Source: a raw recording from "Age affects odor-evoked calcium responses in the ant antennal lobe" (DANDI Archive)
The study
The authors image odour responses in the antennal lobe of living clonal raider ants (Ooceraea biroi) and ask whether odour coding differs between young, nurse-like workers (about two weeks old) and older, forager-like workers (about two months old). Ants received five general odorants or two alarm pheromones, at 3% or 48% in paraffin oil, or the solvent.

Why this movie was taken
It is one of many recordings in that comparison, not chosen for what it shows. A 61-day-old worker was given 3% propionic acid, a general odorant, triggered from 2.4 to 7.4 s. GCaMP6s in Orco-positive olfactory sensory neurons reports calcium in their axons in the glomeruli. Right antennal lobe; up is lateral, right is anterior, though the picture may be rotated or mirrored. Top row: mean of 4 planes 25-70 µm deep; bottom row: mean of 4 planes 85-130 µm deep. Left: fluorescence; right: dF/F against the first 3 volumes (dark grey no change, brighter a rise, black a fall). 40 volumes, 1.21 s apart, 0-47.18 s; 0.385 µm per pixel. Glomeruli outside these planes are missed. Planes were aligned in x and y only, so depth shifts can cause flicker or mottling; slow dimming can be bleaching.

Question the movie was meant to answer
Does calcium in the antennal lobe change when the odour is given, and if so where, when and for how long?

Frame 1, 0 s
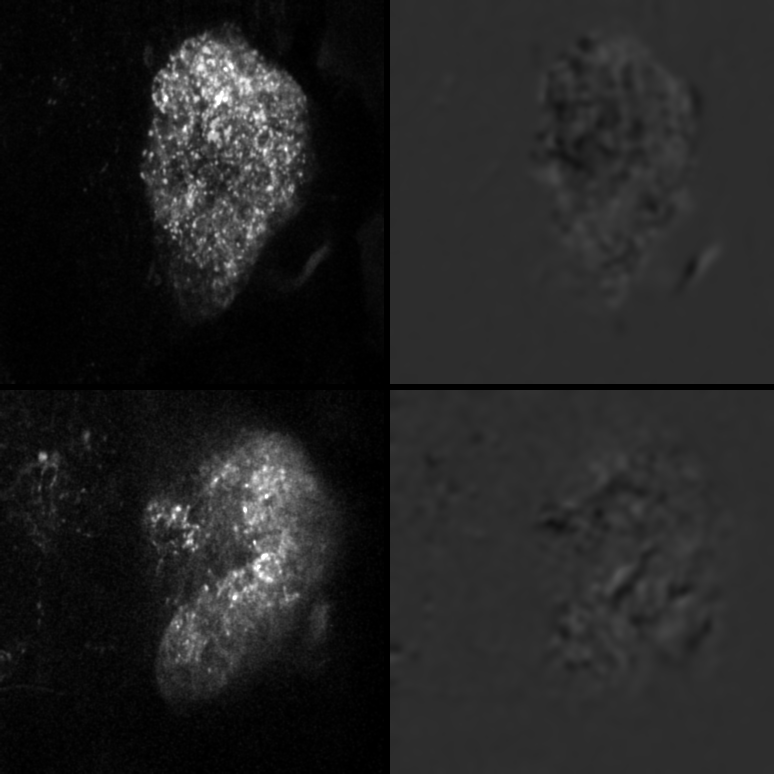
The axons of Orco-positive olfactory sensory neurons fill this antennal lobe, the first odour relay in the ant brain. Their cell bodies lie out in the antenna. In insects generally, neurons expressing the same receptor converge on one glomerulus, where they synapse with projection neurons and local interneurons, which carry no label here. Clonal raider ants have about 500 glomeruli, so each odour can be encoded by which few are active. When spikes reach the terminals, voltage-gated channels admit calcium, which drives transmitter release and brightens GCaMP6s.

Propionic acid will test which inputs this older worker recruits. In other insects, small acids are detected largely by ionotropic receptors that do not need Orco, so the labelled response may be sparse.

For now the axons are at rest. Resting GCaMP6s fluorescence shows a tightly packed, punctate superficial neuropil, probably terminals and varicosities. Deeper, the labelled axons form a curved band partly enclosing a dim region, probably unlabelled core neuropil, with a separate bright cluster beside it. No glomerulus stands out in dF/F; the faint mottling with paired light and dark edges suits slight tissue movement better than calcium. Because this volume belongs to the baseline, it cannot show an odour response.

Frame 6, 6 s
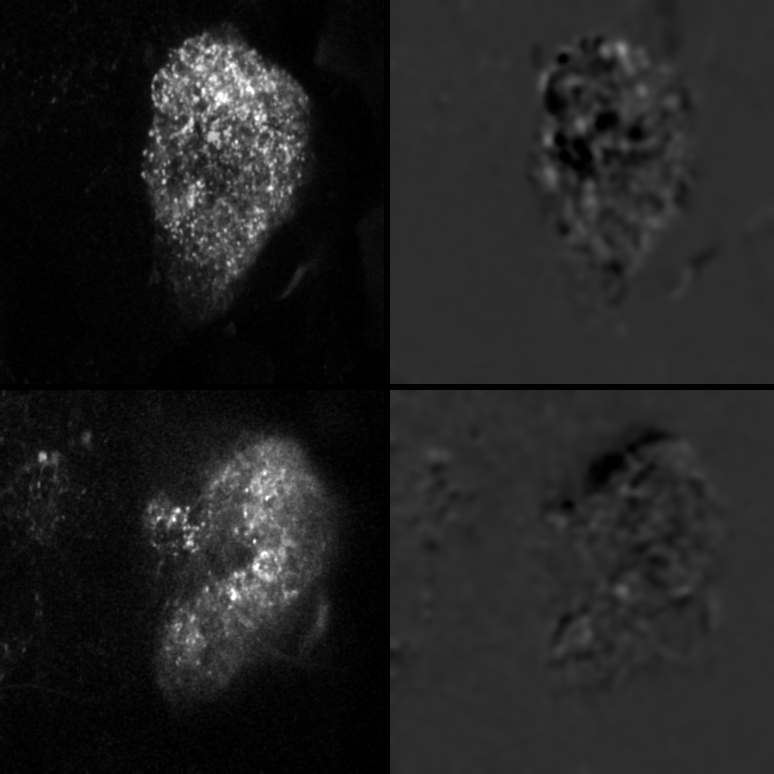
Nearly 4 s after the odour trigger, no glomerulus shows a clear calcium rise. Either the labelled axons in these planes are barely driven by 3% propionic acid, or their response is too weak or late to see yet. That would fit acid detection through Orco-independent neurons, but one trial cannot establish it.

The main change is a loss of signal: dark patches emerge in the superficial neuropil around 5 s and deepen by 6 s, beside scattered small bright spots. Real suppression is possible, since odorants can silence spontaneously active sensory neurons and, in other insects, GABA from local interneurons reduces calcium in their terminals. Tissue movement is more likely. The strand beside the lobe has shifted, and the dark margin of the deep band was already present at about 2 s, before the trigger. A depth shift would move bright varicosities out of the imaged planes. Suppression should keep the same glomerular outlines over several volumes and then recover.

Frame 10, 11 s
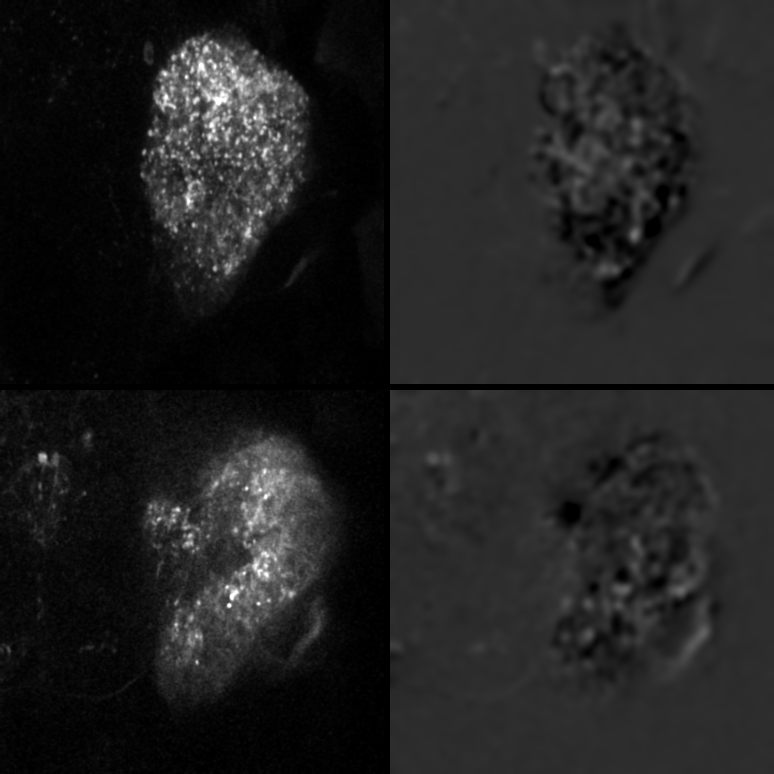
The odour period ends at 7.4 s with no labelled glomerulus showing a convincing calcium rise, and none appears by 11 s. At this concentration, propionic acid either bypasses these Orco-positive axons or drives them too weakly to stand out from the movement.

Broad suppression also looks less likely. The dark patches in the superficial neuropil nearly vanish by 7 s, while the odour is still on, partly return at 8 s, then give way to a dark zone at the tapered end by 10-11 s. Inhibited glomeruli should dim and recover in place.

One local fall does stay in place. In the separate axon cluster beside the deep band, a patch dims by about 20% at 8 s and becomes round by 11 s. In Drosophila, propionic acid lowers calcium in some Orco-positive glomeruli (PMC5960692), so suppression is possible. But the patch eases and deepens as the nearby margin of the band does, so brain movement in depth is at least as likely. That movement is clear elsewhere: by 11 s a fine fibre is clearer beside the deep lobe and the neighbouring strand has shifted. Muscle contractions or haemolymph pumping could cause it. The faint central brightening at 11 s arrives with this shift and has no glomerular outline.

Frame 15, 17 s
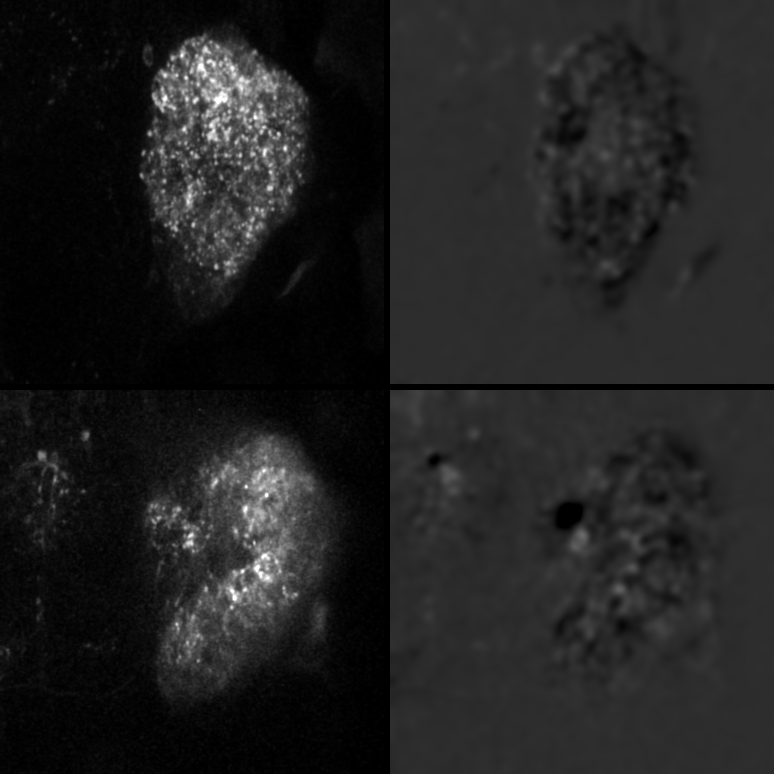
The separate axon cluster beside the deep band now holds two neighbouring sites changing in opposite directions. The patch that dimmed from 8 s stays in place and becomes rounder and larger by 17 s, when its fluorescence has lost about a third of its starting level. Right beside it, a group of terminals starts to brighten between 15 and 16 s, about 8 s after the odour ended, and is about 20% above baseline at 17 s.

The patch could be a glomerulus-like unit losing terminal calcium, through less spontaneous firing or presynaptic inhibition, or one that was unusually active during the brief baseline and is now settling. Slow local drift is as good an explanation, because its signal also moves with the margin of the band.

The brightening is harder to dismiss. Its terminals keep their arrangement while they gain signal, and the mottling in the band eases at 17 s just as the rise begins. That is what calcium entry into one small group of terminals would look like. The onset is very late for direct detection of the odour, so its cause is open. There is no convincing calcium rise elsewhere in the lobe.

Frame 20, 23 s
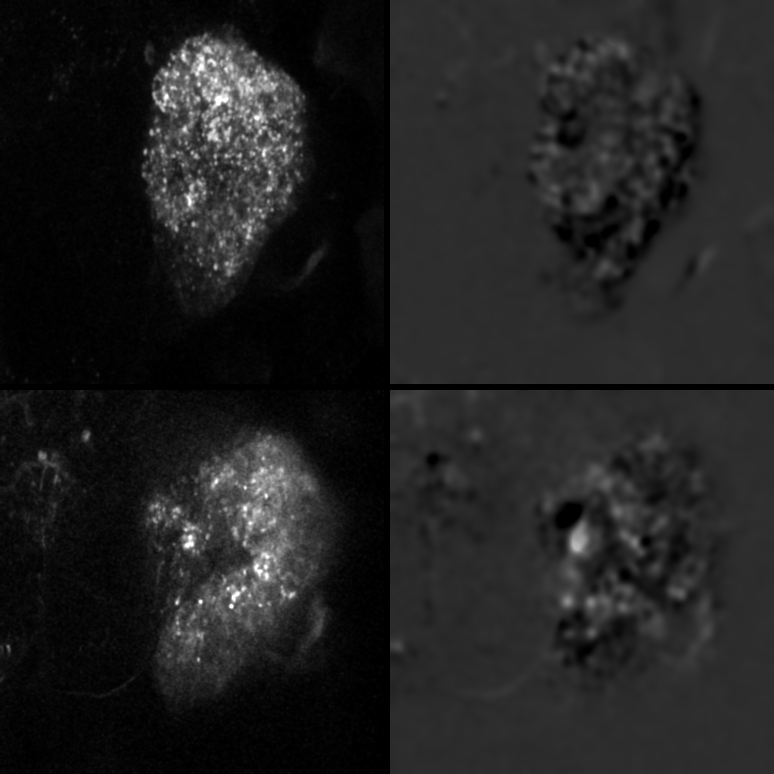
One unit in the cluster beside the deep band is now brightening strongly, and calcium entering its terminals is the best explanation. It climbs from about 30% above baseline at 18 s to about 65% at 23 s, lengthening along the edge of the dimmed patch. In the fluorescence the same group of terminals simply becomes brighter, while the surrounding neuropil at 23 s looks much as it did at 15 s, when this unit was only about half as bright. Depth drift that doubled this unit should have altered its neighbours more.

The rise is still building almost 16 s after the odour ended, unusually late for a direct sensory response. In another recording of this ant given the same odour, the matching unit brightened during the odour, from about 5 s, and stayed high; with isopropanol it only dimmed. A link to propionic acid is therefore plausible, but spontaneous or indirect activity fits this trial's timing better.

The dimmed patch has not recovered by 23 s. Suppression there remains weak evidence, since drift could carry its varicosities out of the imaged depth: a curved fibre below the lobe comes into view over the same interval. The dark rim along the band deepens at 18-22 s and is largely gone by 23 s.

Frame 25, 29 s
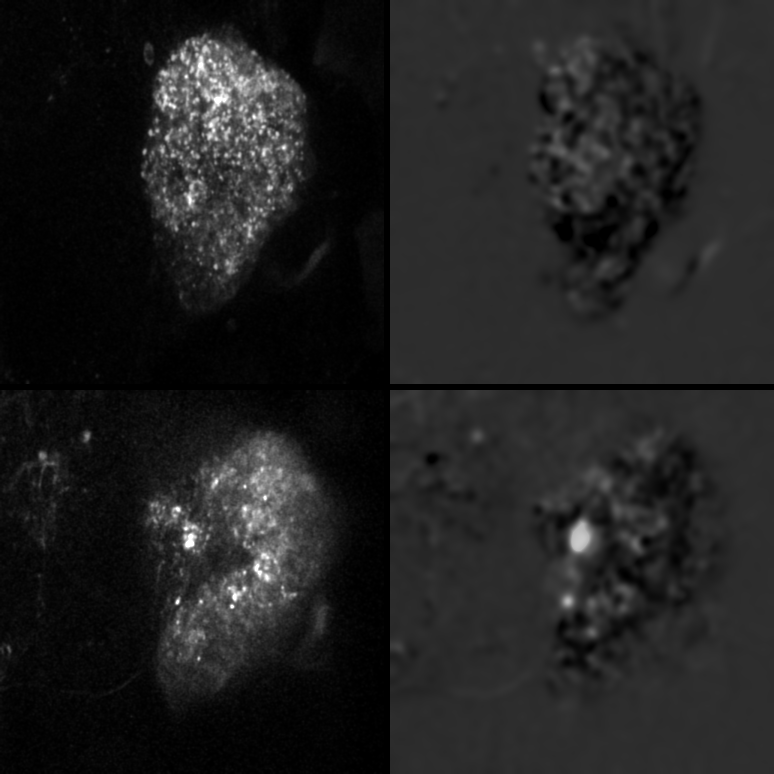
The two sites in the axon cluster beside the deep band now uncouple. The dimmed patch recovers in place, shrinking by 25 s, breaking up at 27 s and largely gone by 28-29 s, with a bright punctum regained at its site. Its neighbour keeps brightening into a compact oval, roughly 10 µm long, and levels off at 90-100% above baseline from 27 s.

This supports calcium in the bright unit: its terminals keep the same arrangement as they brighten, and the oval stays put while mottling across the band waxes and wanes. The recovering patch is less certain. It clears as the margin of the band clears, so varicosities returning to the imaged depth could explain it as well as terminals regaining resting calcium. Uneven drift may also add something to the oval, since the curved fibre below the lobe fades over the same interval.

In Drosophila, Orco-positive axons can respond after an odour ends, and propionic acid sometimes dims a glomerulus and then brightens it at offset, but most such signals return to baseline within 20 s (PMC5960692). A rise that began 8 s after offset and is still high 20 s after it is slower, which suits spontaneous or indirect activity better than direct detection. The superficial neuropil shows only shifting mottling and a persistent dark zone near its taper.

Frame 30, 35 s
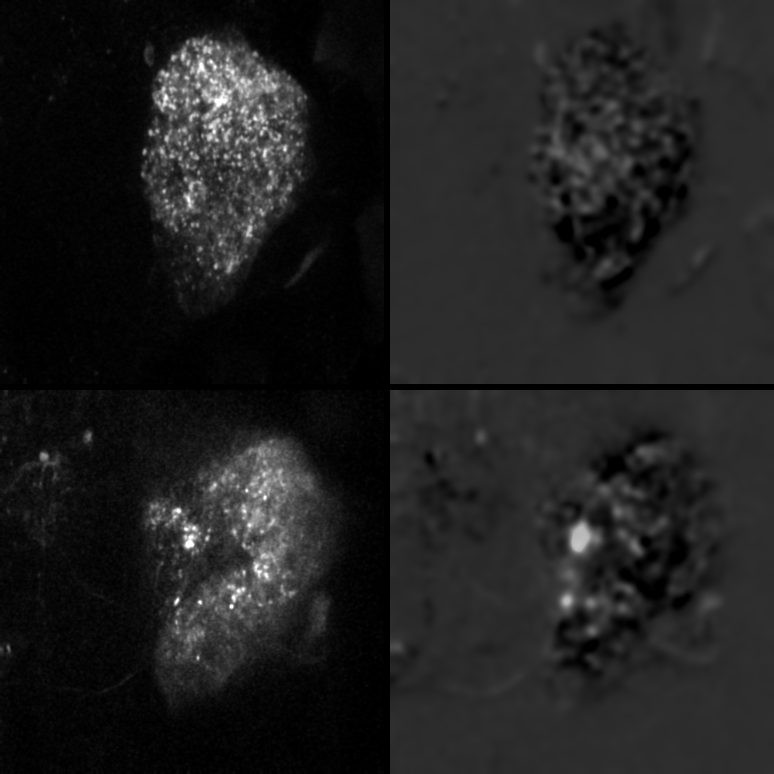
The bright oval in the axon cluster beside the deep band reaches its peak at 30-31 s, at about twice its baseline, then eases slightly to about 80% above baseline at 33-35 s. GCaMP6s usually dims within a few seconds once calcium entry stops, so if this is calcium, as seems likely, the terminals must still be receiving it, probably through continuing spontaneous firing or reduced presynaptic inhibition.

The deep lobe meanwhile alternates between two patterns: its upper margin darkens at 30-31 s, clears at 33-34 s and darkens again at 35 s, as fibres at the lower margin come and go. This suits tissue rocking in depth. The oval survives both positions and dips only slightly when the margin clears, so rocking changes its brightness a little but does not produce it. A lasting displacement may add to it, as a small bright punctum along the band's inner edge persists too.

The neighbouring dimmed site does not return as a stable patch. It darkens briefly at 30-31 s and clears at 33-34 s together with the margin, so these late changes are best read as movement. The superficial mottling peaks at 34 s and eases at 35 s without glomerular outlines, so no new unit joins the late rise.

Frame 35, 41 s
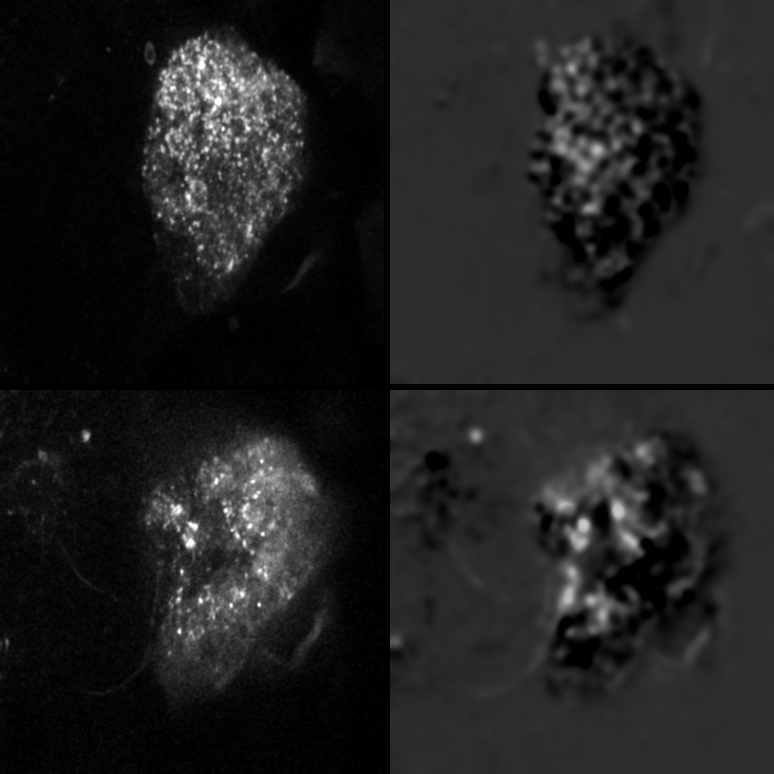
The deep lobe moves abruptly between 40 and 41 s, and the steady oval in the axon cluster loses its form with it. The oval had held at about 75-85% above baseline through smaller swings at 38 and 39 s and the return at 40 s, then split into two smaller spots within one volume as its original site fell to about 50%. At the same moment different varicosities appear along the band's inner edge, the process beside the lobe sharpens, and superficial mottling surges. A shared shift in depth, probably from muscle or haemolymph movement, explains this better than many axons changing calcium together.

The split therefore says little about calcium. It shows that a large shift redistributes the unit's signal, but not that displacement built it: the oval grew over about 15 s while the lobe only rocked. Part of the unit stays bright after the shift, so its terminals may still be active, but from here its brightness mixes calcium with a new depth.

Away from the lobe, a bright punctum on fine branched fibres fades and stays dim even at 40 s, suggesting slow drift or a local calcium fall. No second glomerulus brightens on its own.

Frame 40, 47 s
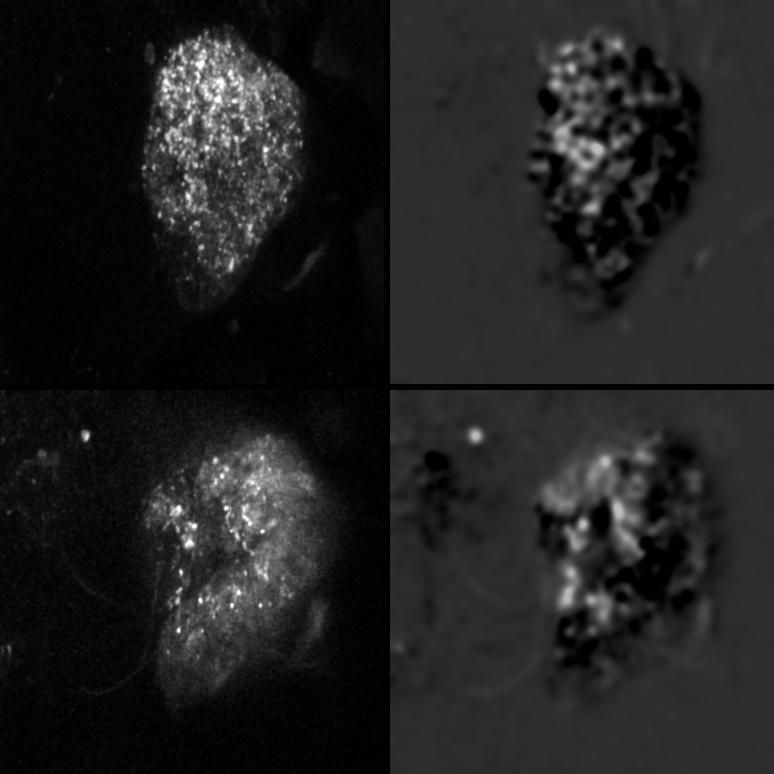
The deep lobe does not spring back after the jump at 41 s; it settles in its new position. The split oval's two spots stay in place to 47 s, the upper one dimmer than at 41 s, and the original site of the unit drifts down from about 60% to about 40% above baseline. Its calcium may be falling, but depth has changed too, so this is not a clean recovery. The gained and lost signal along the band's inner side persists. Separate inputs holding new calcium levels after one abrupt step would be a coincidence, so a lasting depth shift is the better reading there. Outside the lobe, a punctum stays bright while the one on the branched fibres stays dim, also fitting displacement. The upper part of the band brightens from 41 to 44 s, then changes little; slow resettling probably explains it, though local activity is possible. The neighbouring process keeps swinging in and out, so smaller movements continue.

Nearly 40 s after odour offset, one unit in the axon cluster has shown a large, late and probably genuine calcium rise, and no glomerulus has shown a response locked to 3% propionic acid. Weak or brief signals could be hidden by movement, and glomeruli outside these planes remain untested. Orco-independent acid detection is compatible, but unproven.

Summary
Orco-positive sensory neurons in the antenna send axons into the antennal lobe, where, as in other insects, each receptor type probably converges on one glomerulus. Spikes open calcium channels at the terminals, and GCaMP6s reports the rise. At rest (0 s), the axons form a dense punctate superficial neuropil, a deep curved band and a separate cluster beside it.

During propionic acid (2.4-7.4 s), no glomerulus brightened convincingly. Dark superficial patches came and went at 5-11 s without stable outlines. In the cluster, one patch dimmed from 8 s, enlarged to 23 s and recovered by 28-29 s, partly in step with movement. Beside it, one unit about 10 µm long brightened from 15-16 s, peaked at about twice its baseline at 30-31 s and stayed about 80% up to 40 s. The same terminals grew brighter while the lobe around them changed little, so calcium is the best explanation. An abrupt depth shift at 40-41 s split the oval and left the lobe displaced to 47 s. Movement in depth explains most other changes.

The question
The movie answers this partly. I saw no odour-locked calcium rise in the labelled axons, either during 2.4-7.4 s (the 6 s frame) or just after (11 s). One site did change later: the unit in the axon cluster rose from about 8 s after offset (17, 23 and 29 s) and was still raised, though displaced, at 47 s, so its end was not seen. Whether the odour caused it is open. In another recording of this ant with the same odour, the matching unit brightened from about 5 s, during the odour, and stayed more than 100% up for most of the rest; with isopropanol it only dimmed. Two other ants of this age showed no discrete rise there during propionic acid. That makes a variable, long-lasting response possible, but the delay here fits spontaneous or indirect activity as well. The changes elsewhere at 41-47 s follow displacement. Movement could hide weak or brief signals, and some glomeruli were not imaged. Orco-independent acid detection would fit the weak early response but was not tested.

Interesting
1. One unit in the cluster brightened late and for long, beside a patch that dimmed and recovered. I am fairly confident of calcium in the bright unit, but not of an odour link; confidence in suppression of the patch is low, since it also darkened with isopropanol and followed movement. In Drosophila, Orco-positive axons can respond after odour offset, but usually settle within 20 s (PMC5960692). Repeated propionic acid, solvent and no-odour trials with a calcium-insensitive reference fluorophore (PMC9518861) would show whether the onset follows the odour. If the dimming persists, blocking GABA receptors would test inhibition.

2. The deep lobe rocked, then stepped to a new position at 40-41 s. I am fairly confident of movement, but not of its source. Gut or body muscle contractions or haemolymph pumping could cause it. Filming the body and heart during imaging would show which one coincides.

3. Fine fibres and puncta lie outside the lobe; one punctum dimmed while another was bright at 47 s. They could be labelled axons travelling elsewhere, reporter expression in other neurons, or autofluorescent tissue. Their presence is clear, their identity unknown. Tracing them with anti-GFP and anti-Orco staining, alongside unlabelled ants, would identify them.

